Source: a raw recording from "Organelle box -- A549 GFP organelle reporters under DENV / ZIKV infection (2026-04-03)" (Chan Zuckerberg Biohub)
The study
Live A549 human lung adenocarcinoma cells, each well carrying one GFP-tagged organelle marker, were imaged in 3D every 6 h on a spinning-disk confocal, in two uninfected wells, one Dengue-virus well and one Zika-virus well per marker.

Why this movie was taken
It is one of 9 fields from the Zika well (D3) for PNPLA2, collected for comparison with uninfected (A3, B3) and Dengue (C3) fields; nobody chose it for what it shows. Left: GFP-tagged PNPLA2, a lipid droplet marker, as a maximum projection that may not span the cells' whole depth. Right: label-free phase of the same field, one plane, reconstructed from brightfield. 0.352 µm per pixel. Four frames, at 0, 6, 12 and 18 h after the first; filming began a few hours after virus was added, exact delay and dose not given. No channel reports which cells are infected. Fluorescence is reduced in size, with fixed contrast and gamma 0.7; the brightest parts can saturate. Bleaching, drift and focus are uncorrected. Cells can move, divide or detach unseen between frames. Fields of one well may overlap and are not independent replicates.

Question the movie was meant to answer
Do the PNPLA2-GFP signal and the cells' appearance in phase change over 18 h in a Zika-infected well, and if so, how and in which cells?

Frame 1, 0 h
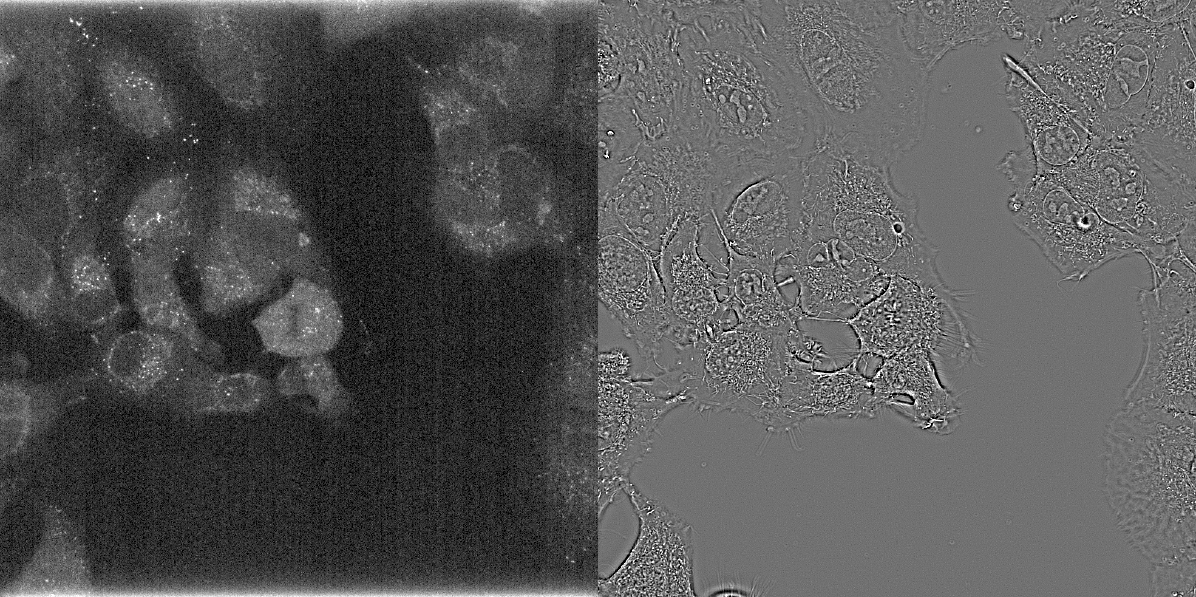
PNPLA2 (ATGL) is the cell's main triglyceride lipase. From other work, it moves between the cytosol, ER and lipid droplet surface, where its co-activator ABHD5 drives it to release fatty acids for mitochondria and membrane building, while G0S2 restrains it. Zika replicates on remodelled ER, the membrane from which droplets bud, and flaviviruses are reported to draw on droplet fat for energy and membranes, and their capsid protein can bind droplets; yet in neural cells Zika lowers ATGL and makes droplets accumulate (PMC9992922), so either direction is possible. The experiment asks whether the lipase's distribution and the cells' form shift as infection could progress.

At this first time, the A549 cells look largely healthy: most are flat and spread, with smooth nuclei, clear nucleoli and thin protrusions into open substrate. PNPLA2-GFP is mostly a weak, diffuse cytoplasmic pool, with small puncta clustered beside the nucleus in some cells, probably lipase on small droplets. A few cells also show a perinuclear rim, consistent with an ER/nuclear envelope pool. The brightest cell, compact and held by retraction fibres at the island's edge, is in mitosis, probably metaphase: it has no nuclear outline, and a short bar of chromosomes lies across its middle where the lipase is excluded. Its thickness helps explain its brightness. Some bright dots lie over thin sheets of cell with little other signal, so not every dot is surely a droplet. Nothing here identifies infected cells, and this is already hours after virus addition, not a pre-infection baseline.

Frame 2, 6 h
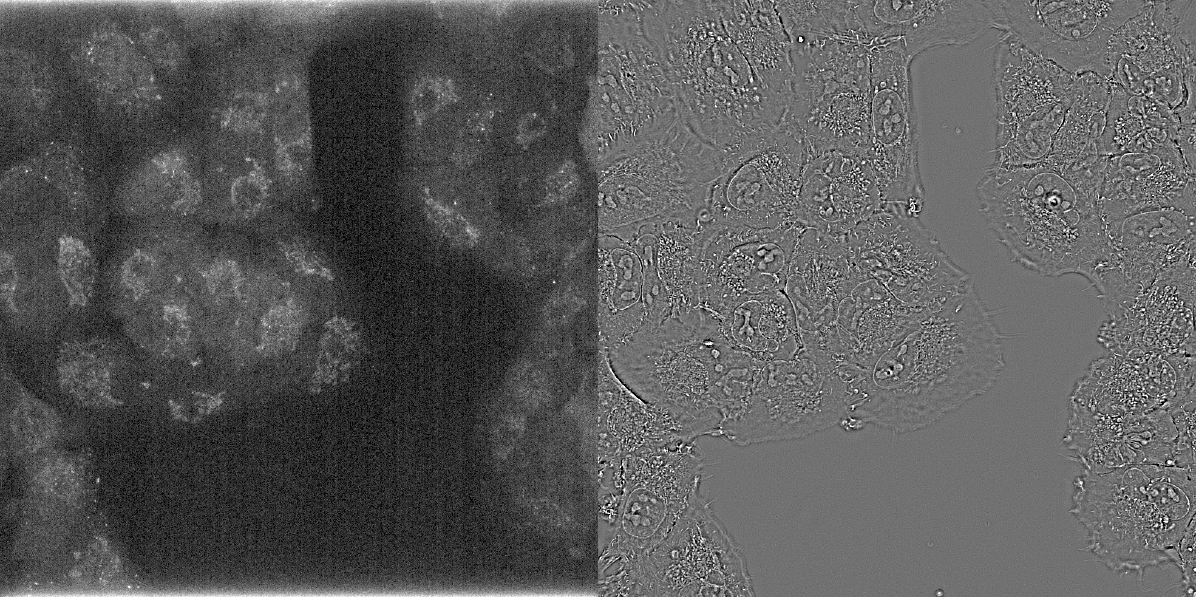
Over these six hours PNPLA2-GFP goes from scattered puncta and a diffuse pool to reticular or ribbon-like patches hugging the nucleus. Most cells across the field now carry such a patch, some curving around the nucleus, while sharp dots have fallen by more than half. The lipase may have left small droplets, or those droplets may have shrunk, leaving more of it on perinuclear ER or Golgi-like membrane; in other work, PNPLA2 reaches droplets through GBF1 and COPI, machinery of the ER-Golgi route (PMC3138737). A different depth in the projection could also hide puncta, so droplet loss is not established. Zika need not be involved: three uninfected fields lose 40-50% of their sharp dots over the same interval, which points to settling of the culture, flattening of the cells, bleaching or focus.

The cells look healthy. The island has flattened and closed its internal gaps, with a broad lamella at its edge, and open substrate has shrunk by nearly a third. The bright compact cell that was in mitosis is gone from the island's edge, where only flat cells with smooth interphase nuclei remain; it has probably divided and its daughters respread unseen. No rounding or large vacuoles suggest cytopathic damage.

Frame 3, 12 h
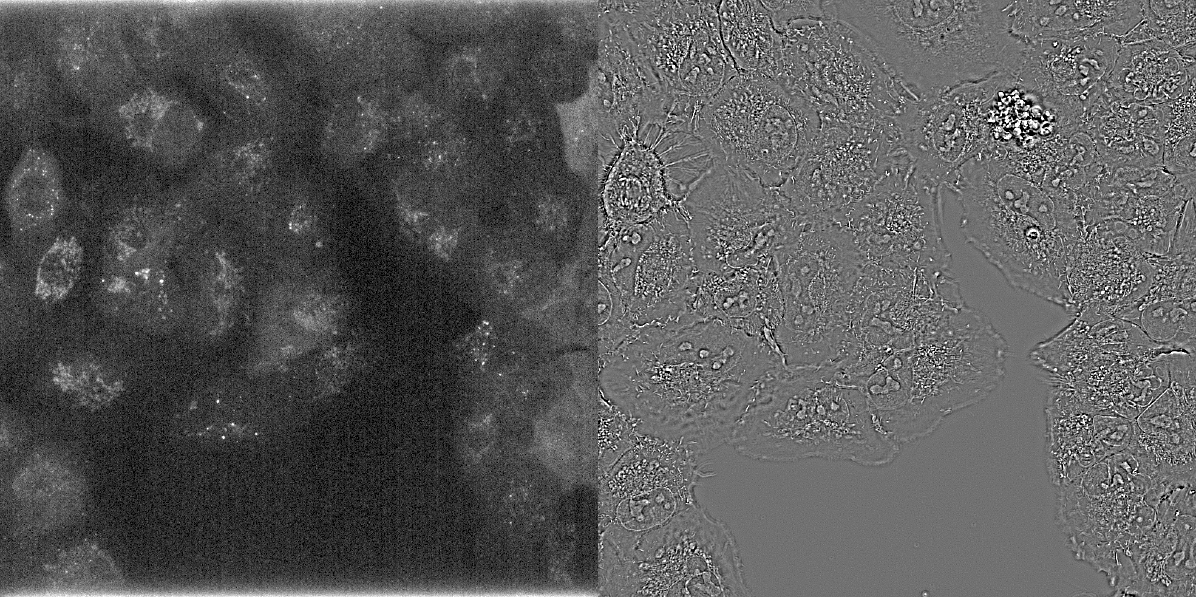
PNPLA2-GFP has diverged between cells. Some keep the reticular perinuclear patch, while others again carry sharp puncta, brightest and partly clumped beside one nucleus in the island and strung through a cell at its lower margin. The lipase is probably back on droplets there, though aggregates or lysosomal GFP could look similar. This weakens the 6 h suggestion of lasting droplet loss: either the shift was reversible or depth hid the dots. Sharp dots roughly double in this field but stay low in three uninfected fields. Zika could raise droplet turnover in some cells, but a second Zika field shows no such rebound, and ordinary differences in feeding and cell cycle remain possible.

One cell near the upper gap has become a cluster of refractile blebs, consistent with apoptosis, without matching bright GFP. Another has contracted onto retraction fibres; it is probably entering mitosis (prometaphase), since its nucleus holds a ring of dense chromosome-like bars in place of nucleoli, and the lipase dots surround this region. That leaves one clearly dying cell, which does not establish a viral effect. Most others remain spread, and the cells have largely closed the upper gap and pushed lamellae into the lower one, so that open substrate falls by another third.

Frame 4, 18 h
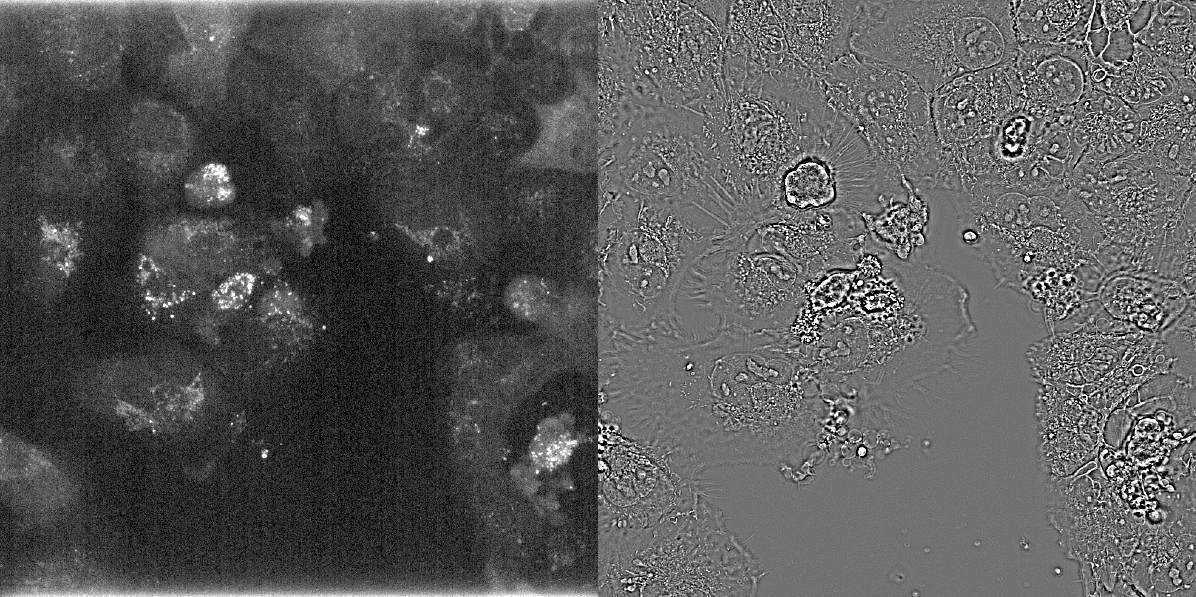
Cell death now involves several cells, at least six, and PNPLA2-GFP has become brightest and most punctate in some of them. One rounded cell in the island carries dense lipase clusters, a contracted granular neighbour is packed with beads, and lobed or blebbing masses at the gap edge and on the opposite bank are also bright. The rounded cell has a scalloped outline and clumped lipase with no visible chromosome plate, so apoptotic contraction is likelier than mitosis. Other failing cells are dim, including a vacuole-filled cell on the opposite bank, so bright lipase is not a constant mark of death. The rounded cell's total signal resembles that of spread cells, so contraction accounts for much of its brightness; but a still-spread neighbour, probably the one punctate at 12 h, now has brighter beads at similar total signal, which suggests lipase gathering onto bodies. Droplets probably enlarged or recruited lipase there; in other work, A549 cells with disabled mitochondria form droplets (PMC3794647). Aggregates or lysosomes remain possible.

The cell strung with puncta at the island's lower margin appears to have fragmented, leaving little GFP, while the earlier blebbed corpse has condensed to less than half its area. The island's margin has pulled back where cells failed, and net gap closure has stopped. Most cells stay spread, several with only faint or reticular lipase. Three uninfected fields show no comparable cluster of deaths, and a second Zika field has only two compact refractile cells. Zika could be responsible, but wild-type A549 cells survived low-dose Zika for six days in one study (PMC7349056), and well effects, imaging stress or crowding could contribute.

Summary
PNPLA2 (ATGL) releases fatty acids from droplet triglyceride and exchanges between cytosol, ER and droplet surface, so its distribution hints at how cells handle stored fat. At 0 h the A549 cells were mostly spread and held diffuse lipase plus small perinuclear puncta; the brightest, compact cell was in mitosis. By 6 h most cells had gathered lipase into reticular patches beside the nucleus, perhaps on ER or Golgi-like membrane, and sharp dots had fallen by more than half, while the island spread and closed its internal gaps. Uninfected fields lost dots too. By 12 h the cells had diverged: some kept the patch and others carried sharp puncta. One cell blebbed and another contracted onto retraction fibres, probably to divide, while neighbours continued to close the upper gap. By 18 h at least six cells had blebbed, contracted or fragmented, gap closure had stopped, and the strongest lipase clusters lay in some of these and in a few spread cells, while other dying cells were dim. Probably droplets grew or recruited lipase under stress, but crowding, aggregates, lysosomal signal or autofluorescence of dying cells could contribute.

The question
The movie answers partly. Both readouts changed: PNPLA2-GFP went from diffuse and punctate (0 h) to reticular in most cells (6 h), mixed (12 h), then intensely clustered in a subset (18 h). Phase showed healthy cells at 0 and 6 h, one clear blebbing cell at 12 h, and several damaged cells at 18 h, mainly in the island and on the opposite bank. Most cells stayed spread without bright clusters. The early loss of dots is not specific to infection, since three uninfected fields and one Dengue field show it. The late change differs from those controls: discrete dots rose to 124 here at 18 h, against 16 to 29 in the uninfected fields and 14 in the Dengue field, and only here did so many cells fail together. A second Zika field reached 43 dots with two compact refractile cells, so this field may be extreme. The movie cannot say whether Zika caused the damage: no channel marks infection, there is no pre-infection frame, and one well per virus cannot exclude a well effect. All fields of every well, with viral antigen staining, are needed.

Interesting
1. Puncta may precede damage. The cell at the island's lower margin carried strung puncta while spread at 12 h and had probably fragmented by 18 h, yet another punctate cell survived with brighter beads. Its total signal hardly changed, so lipase may gather without being made. Fat accumulation may mark stress without dictating death. Confidence is low, since identities cross a 6 h gap. Frequent imaging with a neutral-lipid dye, a death reporter and viral antigen staining would test it.

2. Damage is clustered. Several failing cells lie close together in the island at 18 h. Local viral spread, shared lineage or bystander stress could explain this. The grouping is visible, but its significance is uncertain; spatial statistics across wells with antigen staining would help.

3. The blebbed corpse at 12 h lacked bright GFP, but its condensed remnant at 18 h coincides with a small bright cluster among intact cells. Neighbours may be engulfing it, or it may autofluoresce. Confidence is low; membrane and lysosome markers in 3D, with GFP-negative controls, would distinguish these.

